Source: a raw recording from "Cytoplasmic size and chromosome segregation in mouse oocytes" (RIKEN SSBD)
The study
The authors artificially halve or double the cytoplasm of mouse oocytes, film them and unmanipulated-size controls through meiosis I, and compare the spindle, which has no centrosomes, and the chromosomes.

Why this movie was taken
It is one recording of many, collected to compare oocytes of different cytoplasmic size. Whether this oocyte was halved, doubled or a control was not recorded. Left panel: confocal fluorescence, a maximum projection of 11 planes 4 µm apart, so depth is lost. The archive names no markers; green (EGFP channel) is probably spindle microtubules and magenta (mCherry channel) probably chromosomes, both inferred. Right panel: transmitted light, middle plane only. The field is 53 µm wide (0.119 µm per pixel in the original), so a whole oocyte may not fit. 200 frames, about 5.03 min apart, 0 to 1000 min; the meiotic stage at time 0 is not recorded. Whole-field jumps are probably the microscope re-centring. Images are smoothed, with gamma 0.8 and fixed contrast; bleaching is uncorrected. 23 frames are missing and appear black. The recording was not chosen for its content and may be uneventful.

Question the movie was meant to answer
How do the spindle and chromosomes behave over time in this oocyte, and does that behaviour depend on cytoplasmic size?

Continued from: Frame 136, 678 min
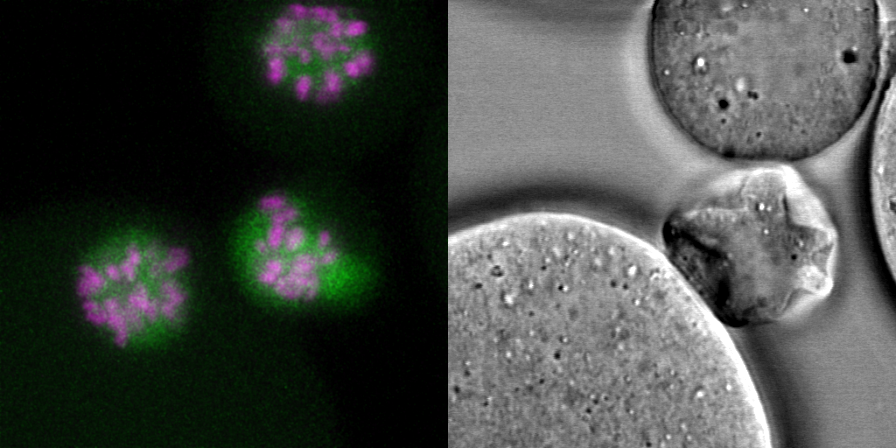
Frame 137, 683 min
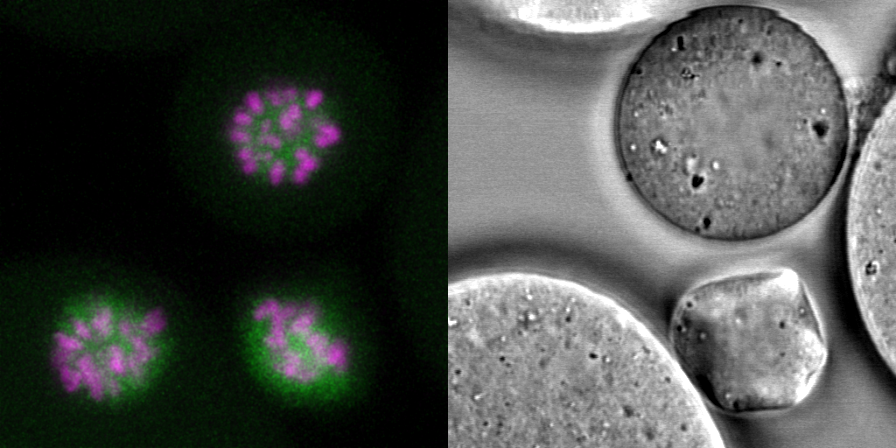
The newer polar body has relaxed much of its surface folding, while all three chromosome sets remain condensed in a meiosis II-like state. Its deep, star-like creases have given way to a few flat facets and corners, suggesting a drop in cortical contraction. It also moved about 5 µm along the oocyte's surface, taking its chromosomes with it, so the single transmitted-light plane may now cut a less folded region. This easy displacement fits a severed or very slack bridge but does not prove abscission.

In that polar body, the dense EGFP patch beside the chromosomes is gone, leaving diffuse signal around them. This weakens my nascent-pole suggestion; a dissolving midzone remnant or rotation fits better. The oocyte's retained set is still about 13 µm across, without clear poles.

The first polar body, now wholly in view, is a smooth sphere about 27 µm wide. Its chromosomes hold their 13 µm rosette despite the field jump, many pointing radially around central EGFP, consistent with an end-on spindle.

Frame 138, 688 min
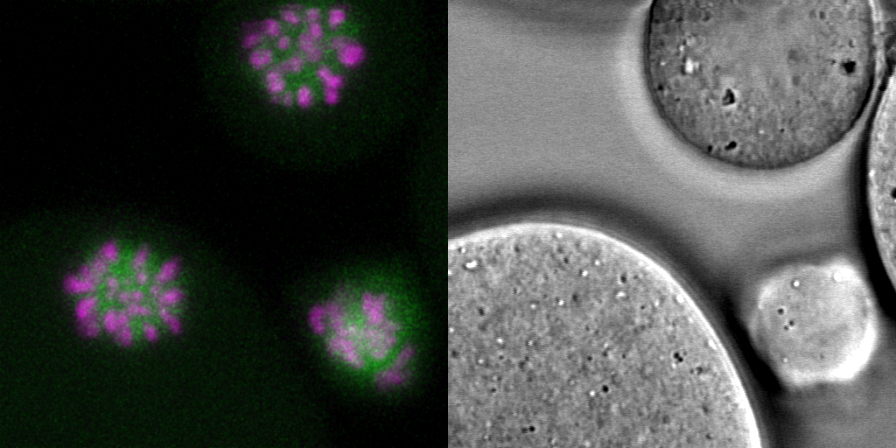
The retained oocyte chromosomes have arranged themselves more clearly around a probable meiosis II spindle. At 683 min they clumped along one side of the EGFP signal. Many now point outward around central EGFP in a rosette about 13–14 µm across, much like the first polar body's. Renewed microtubule assembly, pushing chromosome arms outward around a young spindle, would produce this, but 5 min is short and a small roll toward an end-on view could also do so. No poles can be resolved.

The newer polar body has slid about another 7 µm relative to the oocyte and its chromosomes, further evidence that any bridge is severed or slack. Its own chromosomes remain irregular, with a group near one edge about 5 µm from the rest, so alignment is not evident.

This cell now looks smaller and blurred, probably because the plane cuts nearer its cap, so the relaxation of folding I inferred at 683 min is uncertain.

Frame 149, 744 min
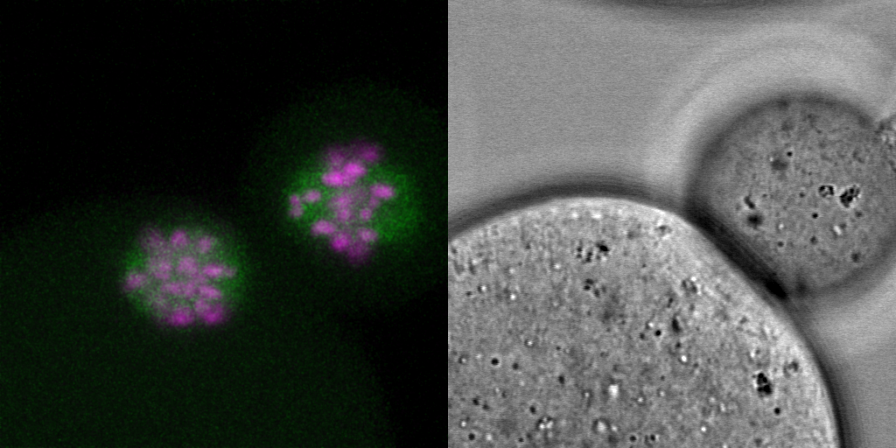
The oocyte and the first polar body have each built a bipolar, meiosis II-like spindle. In the polar body, EGFP-rich halves emerged on opposite sides of the chromosomes by 724 min. By 734 min they flanked an oblique band about 14 µm long, with the spindle about 18–20 µm from end to end. The oocyte showed a similar, shorter arrangement at 734 min. Its band matches the earlier rosette's diameter, supporting the end-on reading, though microtubules probably also gained polarity as motors sorted them.

One small chromosome body has lain near one pole of the polar body's spindle since 729 min, about 10 µm from the band, so congression there is incomplete. By 744 min the band looks looser and the oocyte's set is a rosette again, most simply through rolling. Neither set has separated; metaphase II arrest through Emi2 is known in mouse eggs but unproven here.

The oocyte now presses along a flattened contact against this polar body, which came from the other oocyte, showing compliant cortices that meet without a visible zona. The newer polar body, whose chromosomes lay in two groups at 698 min, has left view.

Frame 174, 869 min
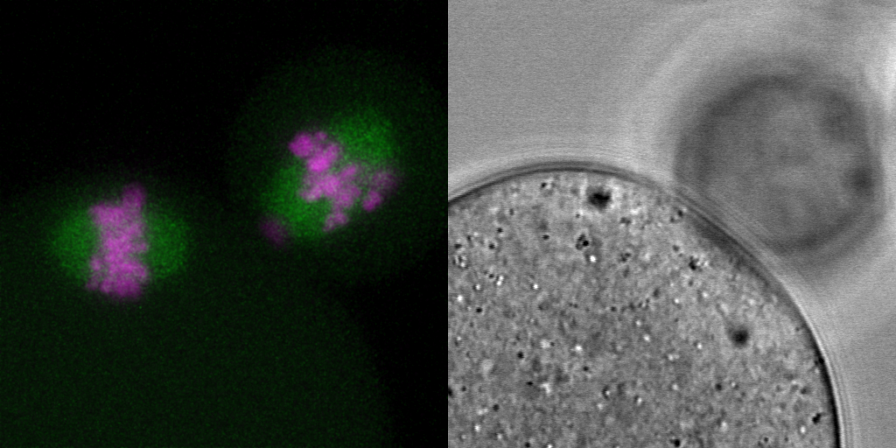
The oocyte now holds its chromosomes on a stable, probably metaphase II, plate. Its rosette persisted from 744 to 804 min, with many chromosomes pointing radially around central EGFP, then turned edge-on by 829 min, tilted at 849 min and returned edge-on. The same plate seen from several angles confirms that rosette and band were views of one structure. It is about 14 µm wide and 6–8 µm deep, on a barrel-shaped spindle about 16 µm long. The spindle lies along the nearby cortex in projection, as mouse eggs typically hold it before activation.

The first polar body is less successful. The chromosome, or small group, first seen near one pole at 729 min is still near or beyond it, about 10 µm from the plate, which itself remains ragged. Rolling alone would not keep it there for 140 min, so a persistent attachment or congression failure is likely.

Neither set has entered anaphase, about 320 min after the oocyte's first division. Emi2 restraint of APC/C fits; in the polar body, checkpoint signalling could contribute.

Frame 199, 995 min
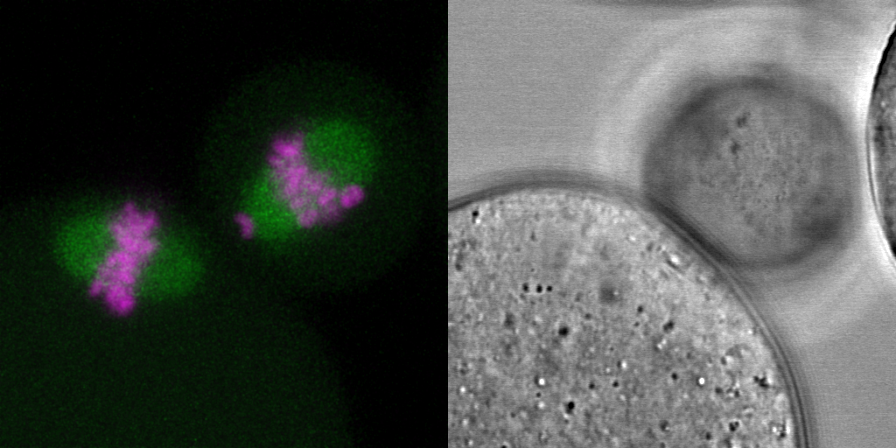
The oocyte is still holding a probable metaphase II plate, now about 445 min after its anaphase I. Its plate appeared nearly face-on at 910 min but edge-on by 935 and 995 min, again best explained by rolling. The plate spans about 14 µm on a spindle roughly 18 µm long. With no sister separation, lasting CSF arrest, in which Emi2 restrains APC/C, remains the likely explanation.

The first polar body has also stayed condensed and bipolar, but its alignment is still imperfect. One chromosome, or small group, persists near one pole, now about 265 min after it was first noted, while others scatter at 935 min and gather into a tighter band by 995 min. This suggests shifting attachments without full correction, although rolling contributes. Retaining so much cytoplasm may help this cell sustain an egg-like M phase, though nothing here tests that.

The oocyte's visible arc fits a diameter of about 64 µm, steady from 749 min onward and slightly larger than the roughly 60 µm of the oocyte that divided first. Both are below the usual 70–80 µm, but only about a quarter of this outline is visible and polar body formation has already removed cytoplasm, so halving is not established. A size effect therefore remains untested here.

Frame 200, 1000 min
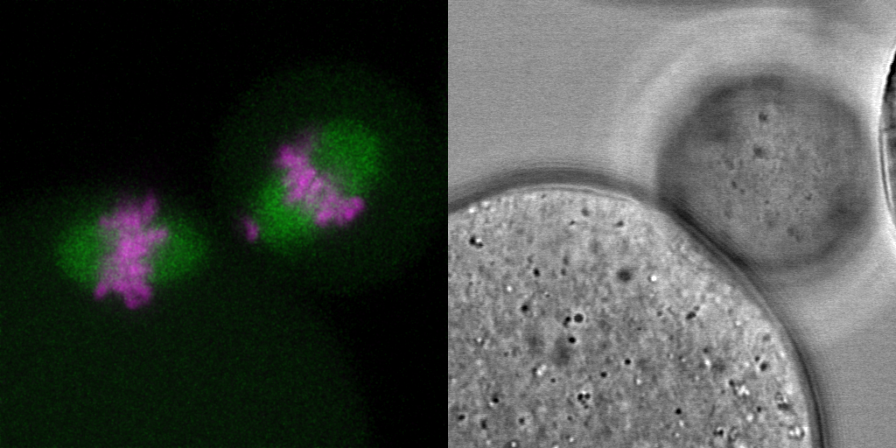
The oocyte ends the recording still in a probable metaphase II arrest, with no anaphase II about 450 min after its first division. Its chromosomes remain at the equator of a spindle about 18 µm long, lying along the cortex. The spindle axis swung roughly 15°, and chromosome arms now project more visibly from the plate. Different granules are also in focus, so a small roll of the cell explains both more simply than loss of alignment.

The first polar body also stays condensed and bipolar. Most of its chromosomes form a somewhat neater oblique band, but the outlier near one pole remains nearly 10 µm away, supporting a lasting congression failure over a transient excursion.

Overall, two oocytes completed meiosis I about two hours apart without visible laggards. The first took about 400 min from nuclear breakdown to anaphase, but the second came into view already in meiosis I, so the delay may only reflect a later start. With neither size class known, it cannot be attributed to cytoplasmic volume; that requires the comparison across recordings.

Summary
A mouse oocyte builds its spindle without centrosomes: chromatin and microtubule-organizing centres probably nucleate microtubules, which motors then sort into two poles. The first oocyte began with an intact nucleus; its nucleolus was gone by 20 min, implying entry into meiosis I. By 126 min it and a second oocyte had chromosomes spread around microtubule masses. These became bipolar by about 166–211 min, and chromosomes gathered from a belt into a plate. The second oocyte left view near 297 min still undivided, as a third entered. The first oocyte's chromosomes probably came from about 22 to 13 µm from the cortex between 362 and 412 min; its homologues separated by 417 min and it pinched off an unusually large polar body. The third oocyte followed by 548 min, its spindle shifting outward as anaphase proceeded. Both splits were abrupt, without visible laggards, consistent with separase activation. Midzone microtubules narrowed and then disappeared, although membrane abscission was never proven. Chromosomes loosened into separate bodies instead of forming nuclei, fitting renewed Cdk1 activity. By 744 min the third oocyte and the first oocyte's polar body had meiosis II-like spindles. Neither entered anaphase by 1000 min; the oocyte probably reached metaphase II arrest.

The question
The movie partly answers how the spindle and chromosomes behave, and does not answer whether size matters. The sequence from nucleus to plate, anaphase and a second spindle is supported at 0, 126, 251, 377, 417, 462, 548, 608, 683, 744 and 1000 min, but it is pieced together from several oocytes. Projection hides depth, so rolling can mimic alignment, elongation or migration, and overlapping cells can add chromosomes to a set. The first divider took about 400 min from nuclear breakdown to anaphase; breakdown in the later one was not seen, so the 131 min gap cannot be read as a slower meiosis. The first spans about 60 µm and the later one, from a partial arc, about 64 µm, below the usual 70–80 µm (PMC4728387). No zona is visible here, unlike in two sibling recordings. This fits manipulated cells but does not establish halving. Testing size requires comparing recordings of halved, control and doubled cells.

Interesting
First, the early polar body, about 27 µm wide, kept condensed chromosomes and a bipolar spindle. Generous cytoplasm may sustain egg-like M phase, but a polar body in a zona-enclosed sibling recording also kept condensed chromosomes and microtubules, so volume may not be the main cause. I am confident of the spindle, assuming the markers, but not of the cause. Cdk1 reporters in polar bodies of different volumes would test it.

Second, one chromosome or small group stayed near a pole of that spindle from 729 to 1000 min. Persistence despite rolling makes misalignment likely; faulty attachment or weak congression could explain it. Kinetochore tracking in 3D and cold-stable microtubule staining would distinguish these, while Mad2 imaging would test whether the checkpoint contributes to its lack of anaphase.

Third, the later polar body was deeply lobed from 563 min, and the cortex beside it shed a 12 µm, chromosome-free bead that began to bulge at 543–548 min. Excess cortical contractility could cause this. The zona-enclosed sibling also formed folded protrusions at anaphase, so losing the zona is not required. Confidence in the shape changes is high, in the cause low. Myosin imaging, ROCK inhibition and sham-manipulated controls would help.

